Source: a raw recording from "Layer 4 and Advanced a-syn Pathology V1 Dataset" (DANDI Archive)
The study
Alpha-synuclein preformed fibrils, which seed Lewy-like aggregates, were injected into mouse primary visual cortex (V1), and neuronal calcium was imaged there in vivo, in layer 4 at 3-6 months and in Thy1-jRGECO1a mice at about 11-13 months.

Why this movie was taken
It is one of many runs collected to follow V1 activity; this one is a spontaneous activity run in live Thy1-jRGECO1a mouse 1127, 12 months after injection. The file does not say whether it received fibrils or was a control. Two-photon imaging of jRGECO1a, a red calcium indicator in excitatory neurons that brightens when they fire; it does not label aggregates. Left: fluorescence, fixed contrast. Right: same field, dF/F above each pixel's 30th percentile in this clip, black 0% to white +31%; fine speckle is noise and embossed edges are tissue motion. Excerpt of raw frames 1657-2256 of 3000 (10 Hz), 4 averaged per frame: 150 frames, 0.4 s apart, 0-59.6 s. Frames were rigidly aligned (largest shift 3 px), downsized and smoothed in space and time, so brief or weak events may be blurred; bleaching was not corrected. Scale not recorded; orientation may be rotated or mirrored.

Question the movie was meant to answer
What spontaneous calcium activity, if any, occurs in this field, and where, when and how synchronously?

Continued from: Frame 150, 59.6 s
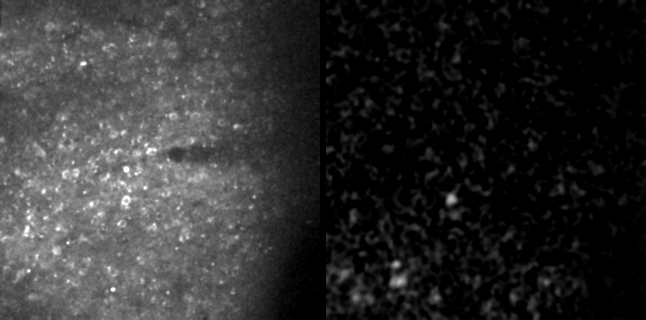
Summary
Excitatory neurons in this V1 field fire sparsely, in small sets that keep changing. Spikes admit calcium, which brightens jRGECO1a; the signal fades once pumps and exchangers outpace entry. Three broad, loosely synchronous coactivations interrupt this pattern, at about 5.2-6.0, 26.0-28.4 and 52.4-53.2 s, with a smaller one near 20.0 s. In each, scattered somata join within one or a few 0.4 s steps, some drop out as others join, and the neuropil lifts by 5-11%, as shared synaptic input would produce. Membership partly recurs: a bottom-corner cell and an upper cell take part in all four, and a top cell and a dim-side cell are clear in those near 5.2, 20.0 and 52.8 s. Some neurons outlast their companions, a compact cell at 28.8 s and a ring-shaped soma at 53.6-54.0 s, probably by repeated spiking. Between events, single cells or small groups take turns. Field-wide troughs recur, for example at 9.2, 20.8 and 40.8 s, with the fine structure of the image almost unchanged, so they probably reflect low neuropil calcium; individual cells sometimes brighten within or just after them.

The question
The movie answers this partly. Spontaneous activity is clearly present: compact, soma-sized signals rise and fall across the measurable field, as at 0.0, 13.6, 28.8 and 59.6 s. Most firing is asynchronous, with broader coactivations starting near 5.2, 26.0-26.4 and 52.4-52.8 s. These recruit widely separated neurons without a visible sweep, and individual cells peak at different times. The events near 5.2, 20.0 and 52.8 s share five or six cells where about one would be expected by chance, though one minute is too short to call this a stable ensemble. Exact synchrony, spike counts and participation rates remain unresolved because of the smoothing and 0.4 s sampling. Tissue movement is clearest at 6.0-7.6 s and along the vessel, and the dim side is poorly measured. In mouse somatosensory cortex, striatal fibril injection raised spontaneous activity and synchrony nine months later (PMC8643497), but nothing here links the activity to synuclein pathology, since treatment is unknown.

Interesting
First, some neurons stay active for seconds after others fade: the compact cell at 26.4-28.8 s and a ring-shaped soma at 29.6-33.6 s. In Thy1-jRGECO1a mice responses fall by half in 0.11-0.18 s (PMC6181368), so repeated spiking is likely, but slow calcium clearance, perhaps age- or disease-related, is possible. Confidence in the persistence is high, in its cause moderate to low. Targeted electrical recording with faster imaging would separate them.

Second, neuropil rises and falls almost everywhere around coactivations, yet it also lifts by about 6% near 43 s with few somata bright. The cells' fine structure keeps its contrast through these swings, which argues against brightness, blood absorption or focus as the main cause. Confidence that they are calcium signals is moderate; whether arousal, long-range input or recurrent firing drives them is unknown. Pupil and locomotion tracking with a calcium-independent reference fluorophore would test it.

Third, a compact point near the bottom stays bright and steady in raw fluorescence throughout, without a soma-like response. It may be jRGECO1a trapped in lysosomes, known in these mice (PMC6181368), lipofuscin, a filled neurite or an unresponsive cell. Confidence is low. Emission spectra, unlabelled age-matched controls and later histology with lysosomal and aggregate staining could identify it.

